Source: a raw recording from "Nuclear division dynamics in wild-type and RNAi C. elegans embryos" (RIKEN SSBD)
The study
A collection of 3D time-lapse recordings of early C. elegans embryos, either wild type or with one gene silenced by RNAi, made to measure nuclear division dynamics.

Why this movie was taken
It is one of the wild-type (N2) recordings in the collection, with no gene silenced; it was not selected for any particular event. Imaging is label-free DIC, so there is no fluorescent marker: contrast comes from optical differences within the embryo. The six panels show the same embryo at the same time in six focal planes 3.5 µm apart, in reading order (left to right, top row then bottom row). A nucleus can pass from one panel to the next, and the same object may appear in neighbouring panels. Material between or outside these planes may be missed. Scale 0.158 µm per pixel; no scale bar or printed clock is mentioned. 180 frames, 40 s apart, from 0 to 119.3 min; zero is the start of recording, and time since fertilisation is not recorded. Anterior is not marked. Each frame was shrunk and divided by its median brightness, so overall brightness changes are not meaningful. 21 frames are missing and appear black; these are gaps in this copy, not events.

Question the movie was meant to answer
When and where do nuclei divide in a wild-type early embryo, and how do their number and positions change over time?

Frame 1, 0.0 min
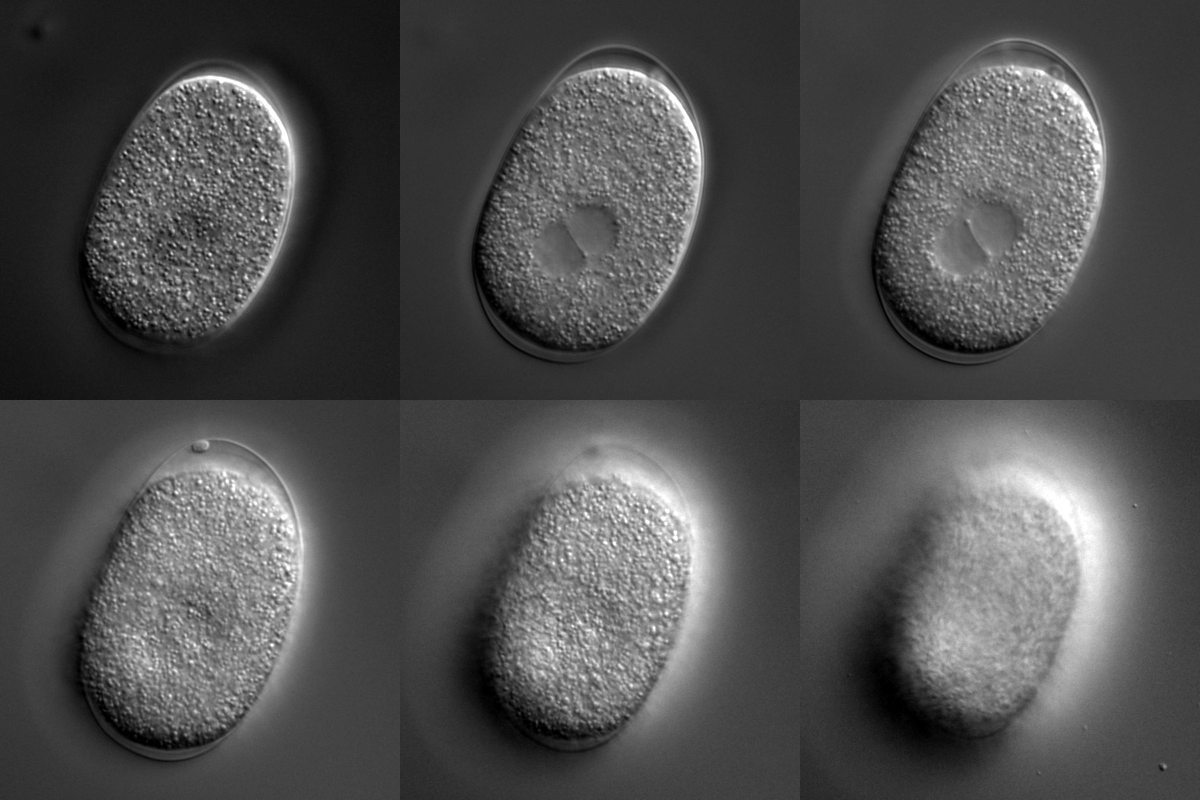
The system is a one-cell C. elegans embryo, a zygote inside its eggshell, with the maternal and paternal genomes still in separate pronuclei. The two pronuclei have met and lie pressed together, seen as two smooth, yolk-free discs sharing a flat boundary in the second and third planes. DIC reveals them because they exclude the refractile yolk granules and other organelles that fill the cytoplasm. Both envelopes still look intact, so the zygote is probably in late prophase of its first mitosis.

The pair sits off-centre, nearer one end, while a small body that is probably a polar body lies under the eggshell at the opposite end. In other embryos, polar bodies usually mark the anterior and pronuclei meet in the posterior half, so both clues suggest that the polar-body end is anterior.

From other work, sperm-derived centrosomes organise microtubules, and dynein moves and rotates the pronuclear complex to the centre. After envelope breakdown, PAR polarity biases cortical pulling on the spindle, yielding a larger anterior AB cell and a smaller posterior P1. Their descendants then divide on different schedules. This unperturbed recording will show the timing and placement of those divisions, providing a reference for gene-silenced embryos.

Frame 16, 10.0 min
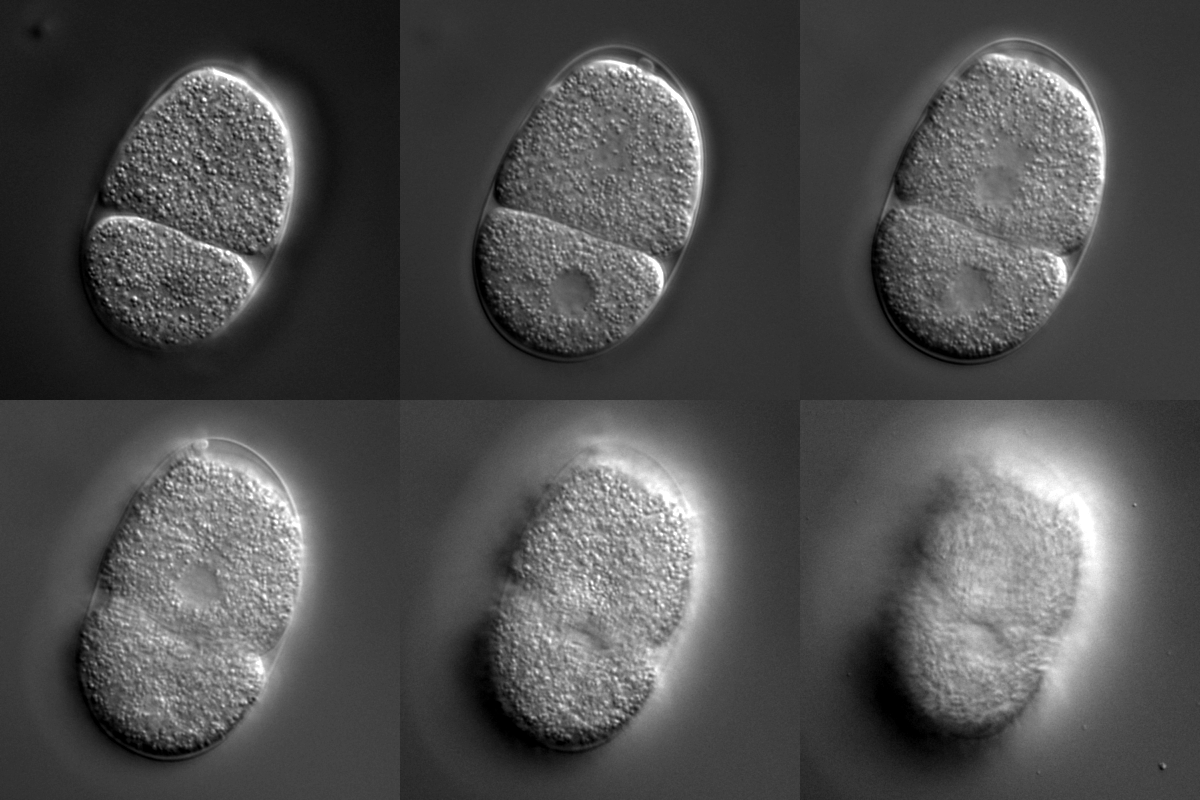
The zygote has completed its first mitosis and divided unequally into two cells. By 1.3 min the joined pronuclei had moved to the centre and turned so that their shared boundary lay closer to the long axis, as expected if dynein pulling on microtubules centres and rotates the complex. By 3.3 min both nuclear outlines were gone, leaving an elongated granule-poor zone along that axis, so the envelopes had broken down and a spindle had formed.

A furrow was cutting in by 5.3 min, and a boundary separated the daughters by 8.0 min. It lies off-centre, probably because stronger PAR-biased pulling drew the spindle posteriorly and shifted the furrow signal with it. The larger cell is at the polar-body end, which supports calling that end anterior: it is AB, and the smaller cell is P1. Each now has one rebuilt nucleus, P1's in the second and third planes and AB's in the third and fourth, so both are in interphase or early prophase.

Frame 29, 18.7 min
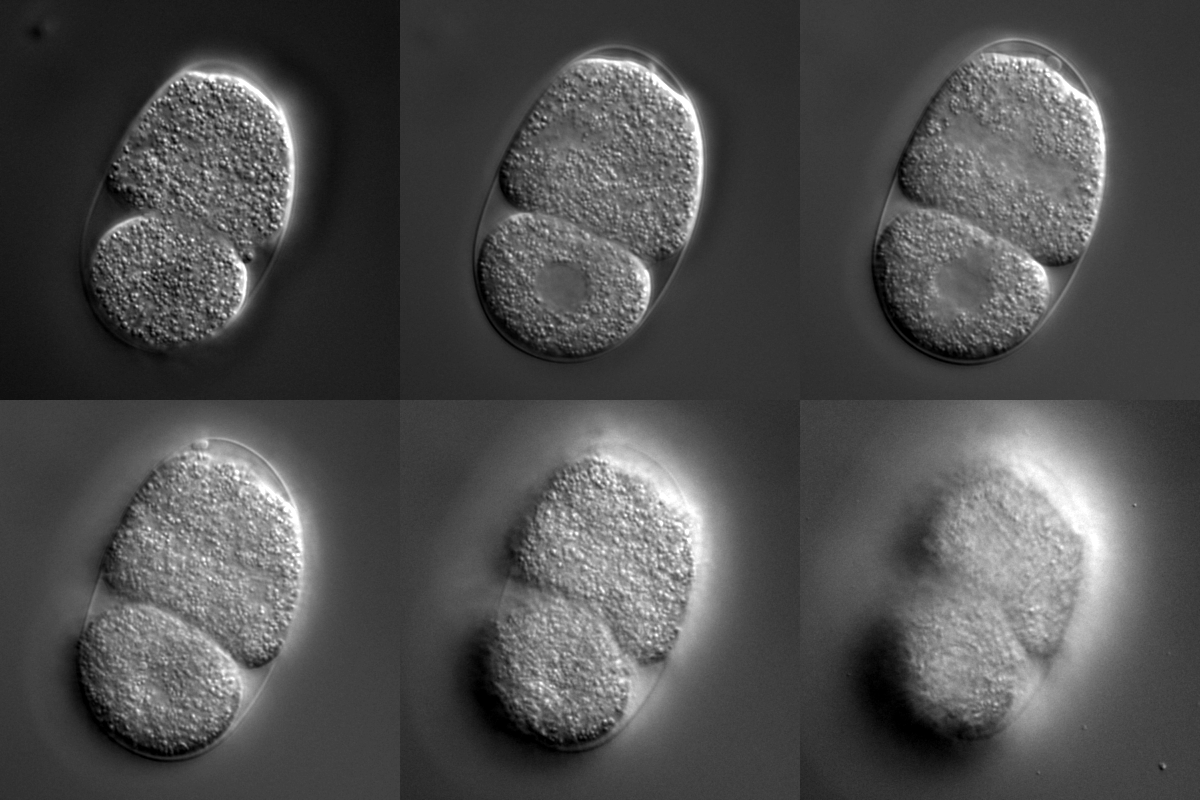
AB has entered mitosis ahead of P1, the first split in division timing between the two lineages. Both nuclei swelled until about 16.0 min, as expected while they import protein and replicate DNA, and AB's nucleus moved toward its cell centre. AB's nucleus then shrank and lost its round outline at 17.3 min, so its envelope was probably breaking down. Now a granule-poor band lies across AB, roughly transverse to the embryo's long axis, marking the spindle. AB has skewed within the eggshell, one flank sliding posteriorly beside P1. An elongating spindle pushing against the confining shell could cause this, but so could chiral cortical flows, which in other embryos accompany a large skew of AB's spindle (PMC7394549). No complete cleavage is visible.

P1 has rounded up but keeps its nucleus, so it is probably in prophase. In other embryos, PAR polarity enriches the mitotic activator PLK-1 in AB, and the ATL-1/CHK-1 checkpoint further delays P1, together giving a lag of roughly 2 min (PMC7859328). The clear region around P1's nucleus now extends toward AB, possibly a centrosomal zone aligning with the long axis.

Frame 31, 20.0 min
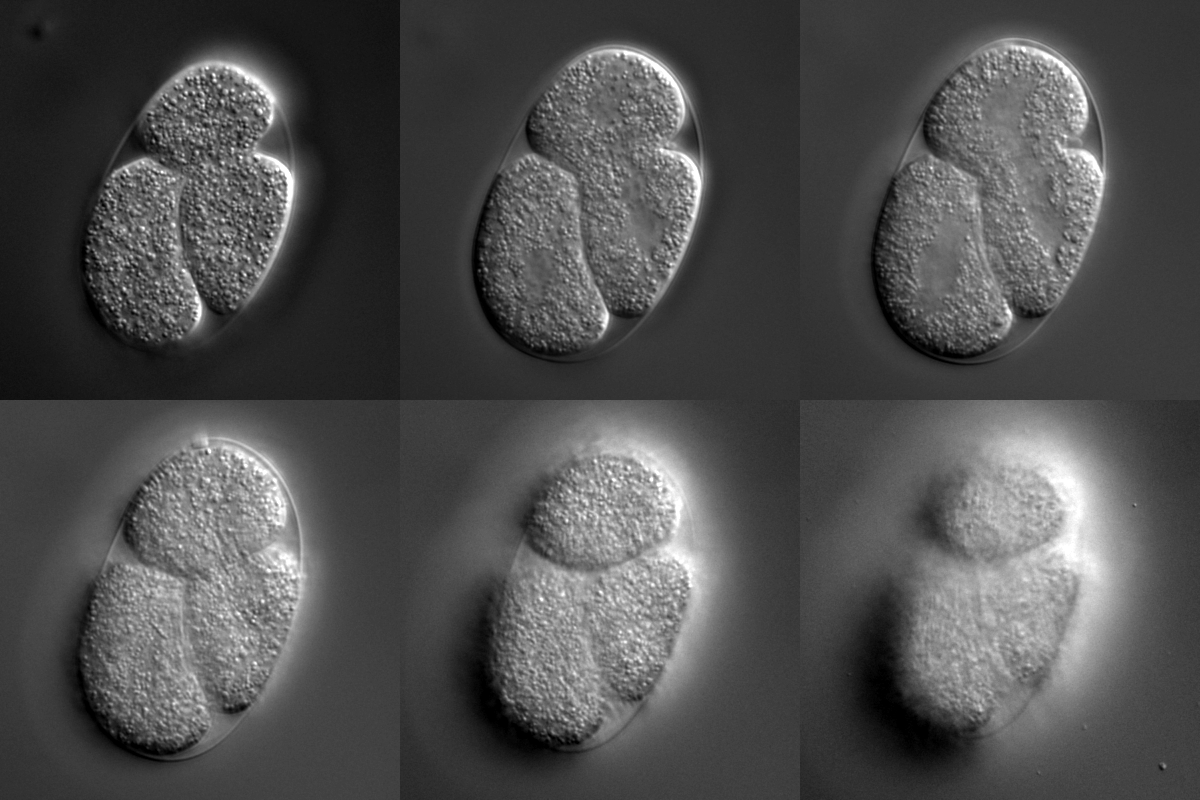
AB is now in cytokinesis, and its skewed division is setting up the embryo's second body axis. The spindle's granule-poor zone has swung from transverse to steeply oblique, and the posterior-going daughter has slid down one flank beside P1. A furrow pinches AB between the daughters: a neck still joins them in the first three planes, while a boundary separates them in the fifth, so actomyosin constriction is probably advancing unevenly around the cell. Clear cytoplasm runs through the neck into both halves, as expected around a late-anaphase spindle and its asters. In other embryos, the daughter displaced posteriorly becomes ABp and its side becomes dorsal, so P1 is being pressed toward the future ventral side.

P1 has followed AB into mitosis. Its round nuclear outline has given way to an irregular clear zone along the long axis, so its envelope has probably broken down and a spindle is forming, roughly 2 to 3 min after AB's. That orientation supports the earlier suggestion of centrosome alignment, though squeezing by ABp may contribute to P1's elongation.

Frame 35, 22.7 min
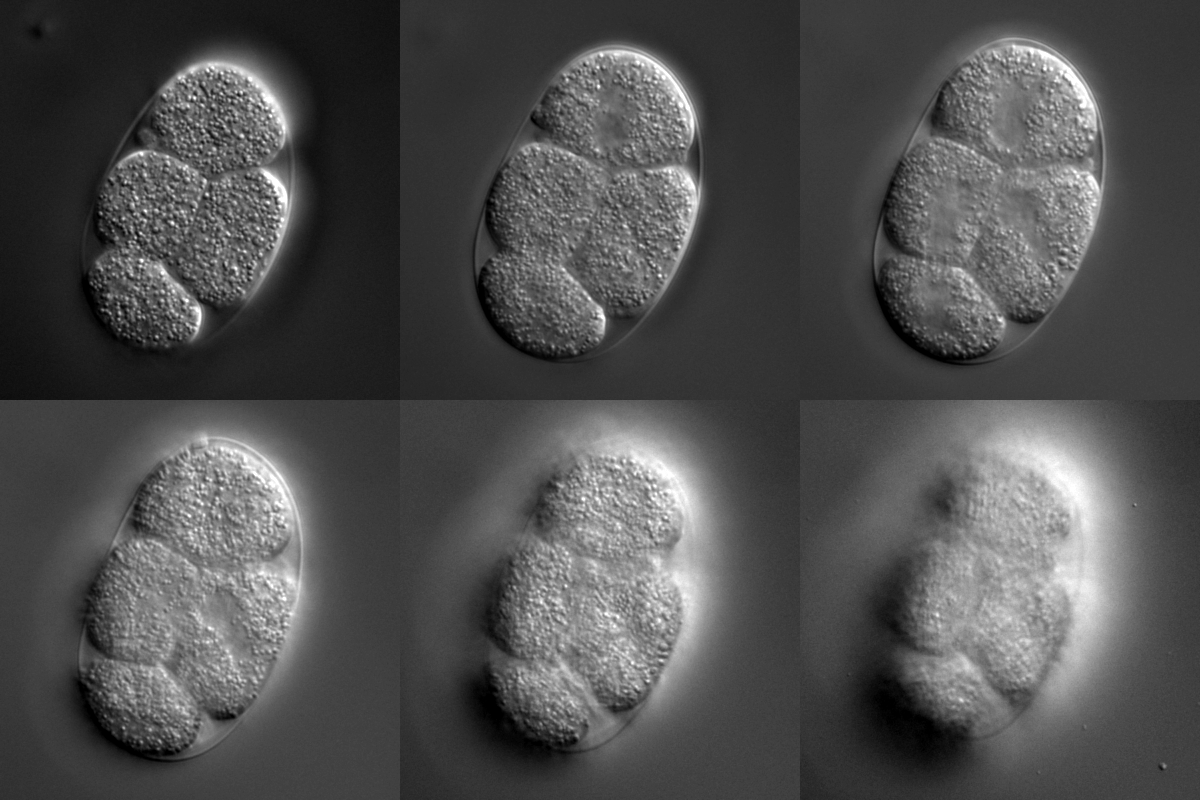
The embryo has reached the four-cell arrangement, with ABa anterior, ABp on the future dorsal flank, EMS opposite it and P2 at the posterior. AB's neck narrowed through 21.3 min, and ABa and ABp looked separate by 22.0 min. P1's granule-poor zone stretched along the long axis, consistent with anaphase elongation. By 22.0 min a boundary crossed P1 in the deeper-listed planes while the first planes had only a notch, so its furrow is also closing unevenly. Now the second plane still shows a neck, so cytokinesis may be unfinished. P1's furrow trails AB's by about 2 min, preserving the earlier mitotic lag.

P2 is smaller than EMS, as expected when PAR polarity displaces the spindle posteriorly. P2 now touches both EMS and ABp; in other embryos, these contacts let P2 send Wnt/Src signals to EMS and Notch signals to ABp. Clear areas persist in ABa and ABp, where nuclei are probably reforming.

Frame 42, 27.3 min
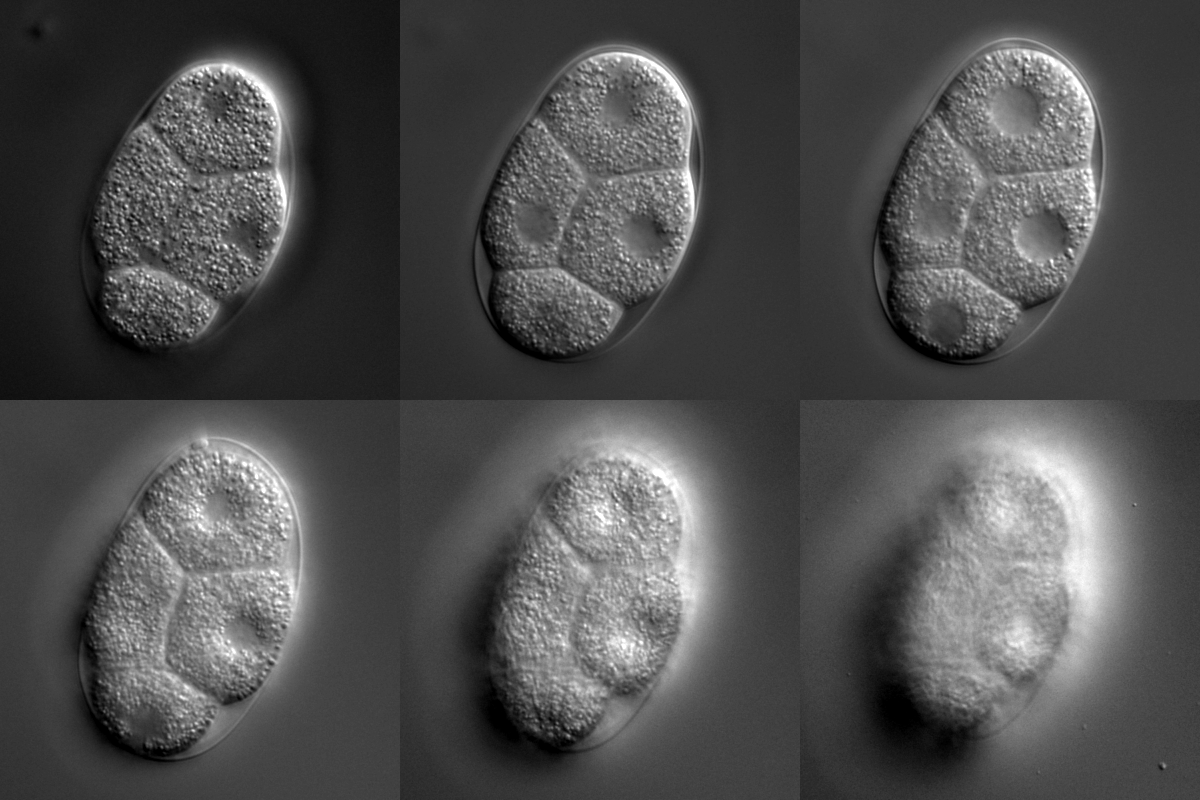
All four cells have left mitosis and rebuilt interphase nuclei. The EMS–P2 boundary is continuous by 23.3–24.0 min where a neck had remained, so P1's cytokinesis is probably finished. ABa's nucleus is round by 23.3 min and ABp's is clear by 24.0 min; EMS and P2 have distinct nuclei by 26.0 min. The AB nuclei are now larger and crisper, consistent with a head start in nuclear import and DNA replication, so the AB–P1 lag persists. P2's nucleus has shifted from near EMS toward the posterior, and ABp's toward its outer dorsal flank, probably carried by centrosomes and microtubules.

The rounded cells have meanwhile spread against one another, replacing deep clefts with straight, angular contacts. Falling cortical tension after mitosis, with adhesion, probably drives this; in other embryos HMR-1/E-cadherin contributes. ABp and EMS both keep broad contact with P2, preserving the route for its Notch and Wnt/Src signals, although signalling itself is invisible here.

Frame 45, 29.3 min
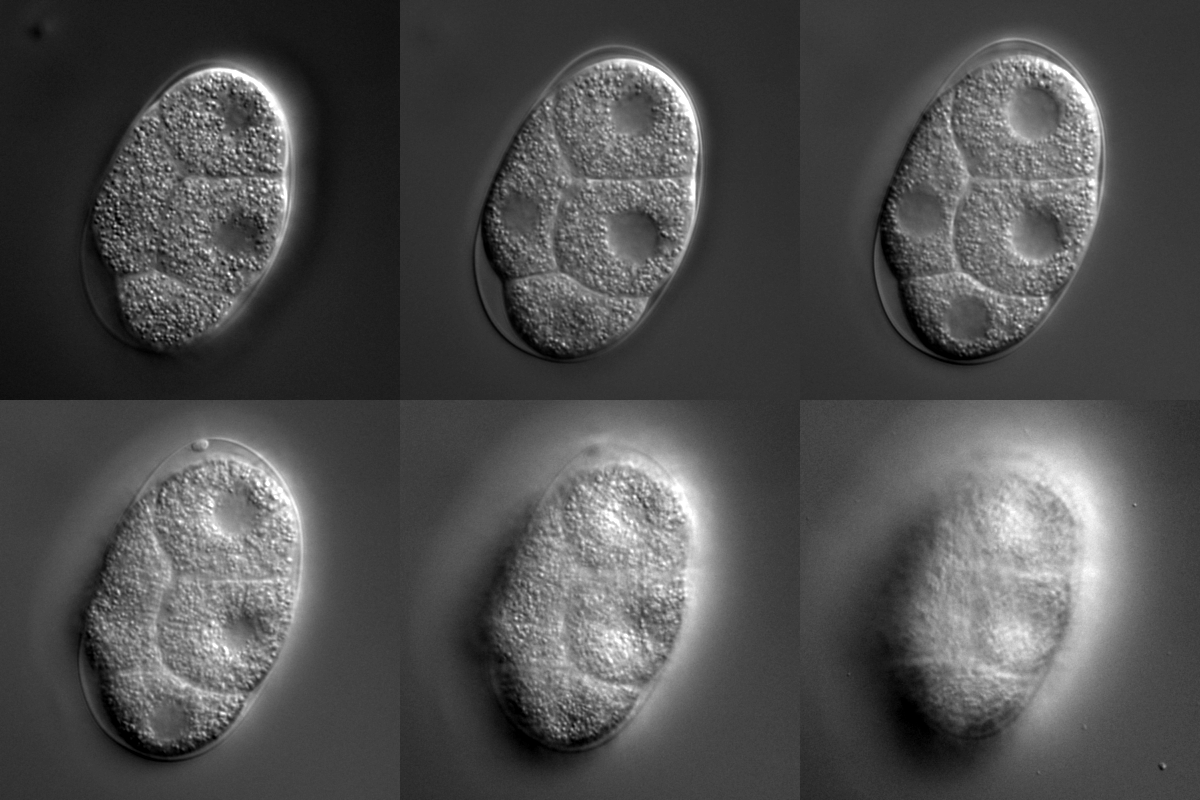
All four cells are still in interphase or early prophase with intact nuclear envelopes, but their contacts have been remodelled. ABa and ABp now bulge into EMS, and EMS has spread anteriorly as a tapering flank along ABa's ventral side. P2 has likewise spread dorsally beneath ABp, closing the cleft that separated them at the shell by about 28.7 min. The ABa–ABp boundary has become straight and transverse, while ABa has drawn back from the anterior shell by about 1 µm.

This suggests that AB-cell cortices are tenser than those of EMS and P2, perhaps an early step of mitotic rounding, although active EMS spreading could produce the same shapes. The larger ABp–P2 contact would give Notch signalling more membrane to act across.

The nuclei keep enlarging, with the AB pair still largest, preserving their lead. ABp's nucleus has moved inward from the dorsal flank by about 1 µm, possibly through microtubule-based centring before spindle assembly.

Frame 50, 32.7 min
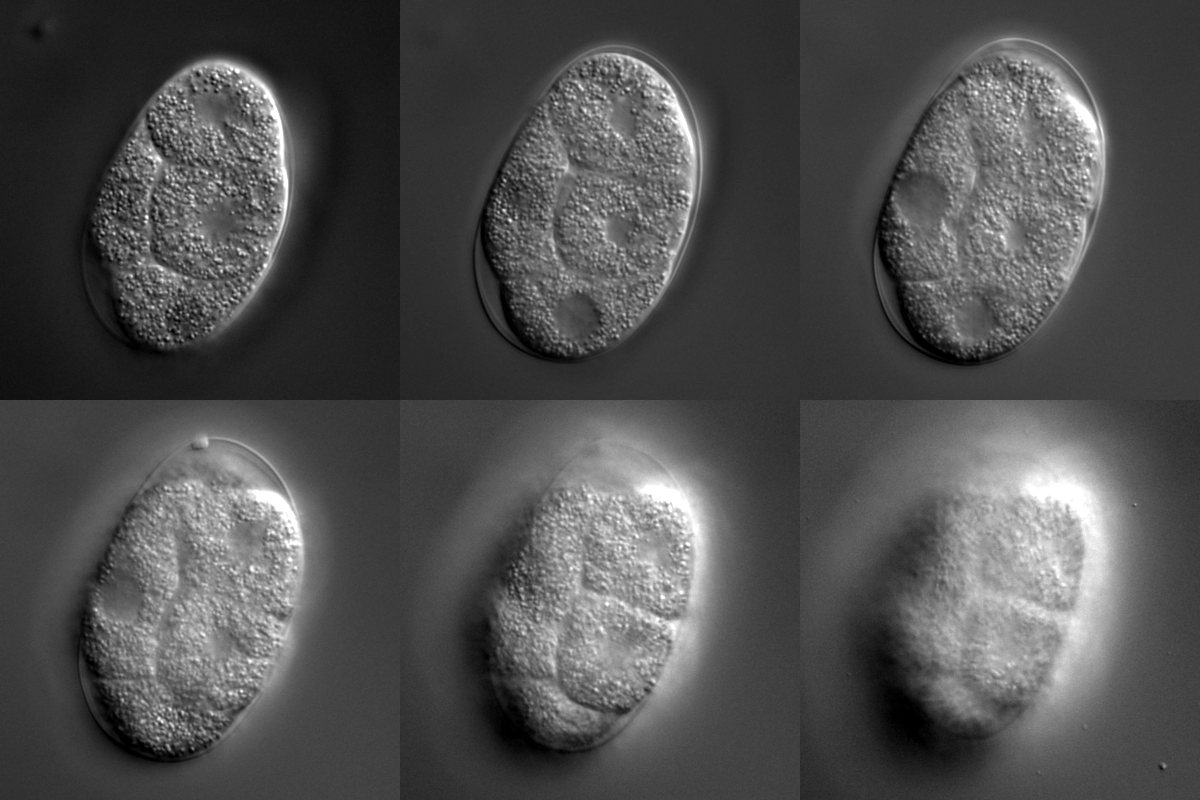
ABa and ABp have entered mitosis nearly together, about 13 min after their mother AB did, while EMS and P2 still have nuclei. Both AB nuclei were large and round at 30.0 min but smaller and ill-defined by 31.3 min, so envelope breakdown probably began between them.

By 32.7 min each AB cell has granule-poor areas in both the first two and the fourth and fifth planes, suggesting anaphase spindles running through the depth of the embryo, along its future left–right axis. The deeper-listed part of ABa has pulled back from the anterior shell, and the ABa–ABp boundary lies more posteriorly there than in the first plane. The spindles are therefore probably skewing. In other embryos, chiral actomyosin flows drive this skew and place left daughters anteriorly; the first planes would then be the left side. Cleavage is not yet evident.

EMS's nucleus is larger, with an uneven clear zone around it, probably prophase. P2's nucleus has moved from the third and fourth planes to the second and third, still intact.

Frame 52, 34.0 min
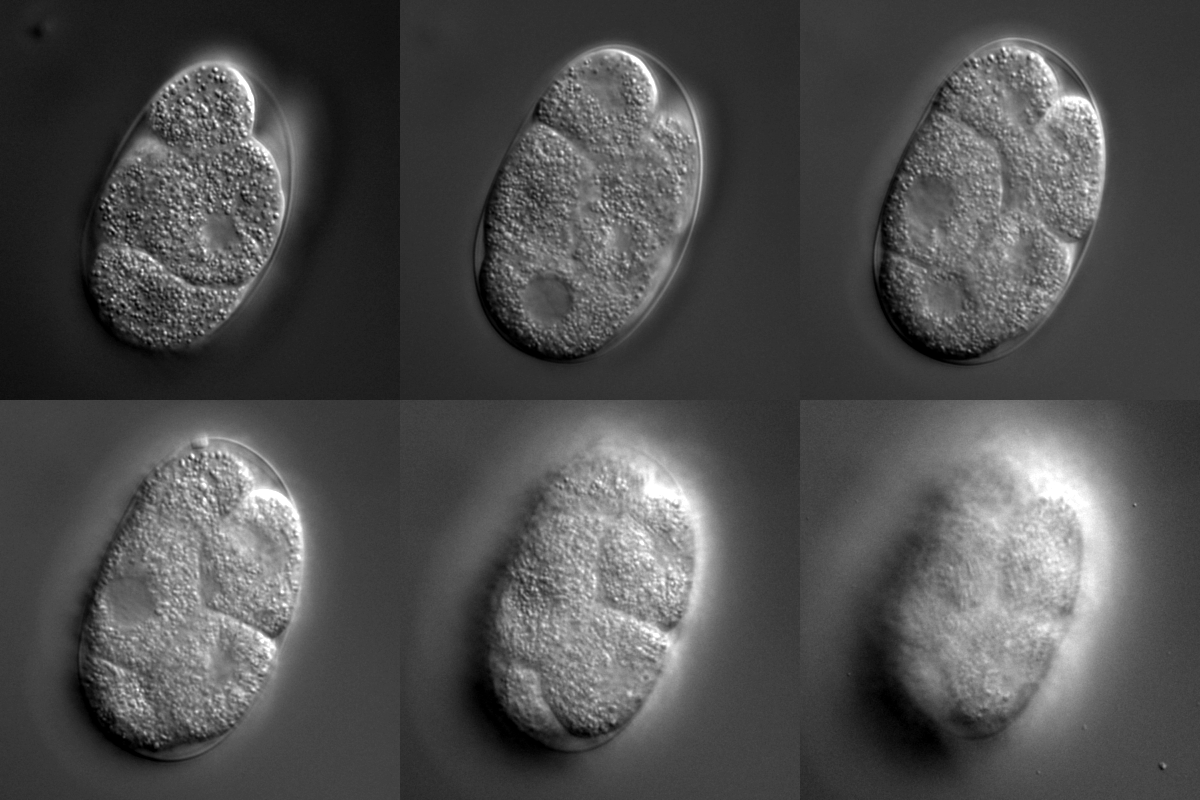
ABa and ABp are dividing with a strong skew, giving the embryo visible left–right asymmetry. Most of the displacement occurred by 33.3 min. In the first three planes, ABa's presumed left daughter, ABal, has pushed into the anterior end; in the third to fifth, its sister ABar bulges dorsally and farther back. A deep anterior–dorsal cleft separates their lobes, so cytokinesis is well advanced. In the first plane, ABp's presumed left half, ABpl, apparently spreads ventrally over EMS, while a clear area in the third and fourth marks its probable sister, ABpr. The ABpl–ABpr boundary is not resolved, so this division may be unfinished.

This supports the earlier left-side assignment. Chiral cortical flows probably turn the anaphase spindles, with eggshell confinement and cell contacts shaping the displacement. EMS and P2 still have visible nuclei. EMS now meets ABal and ABpl along a rounded front, perhaps from early mitotic rounding or their displacement around it.

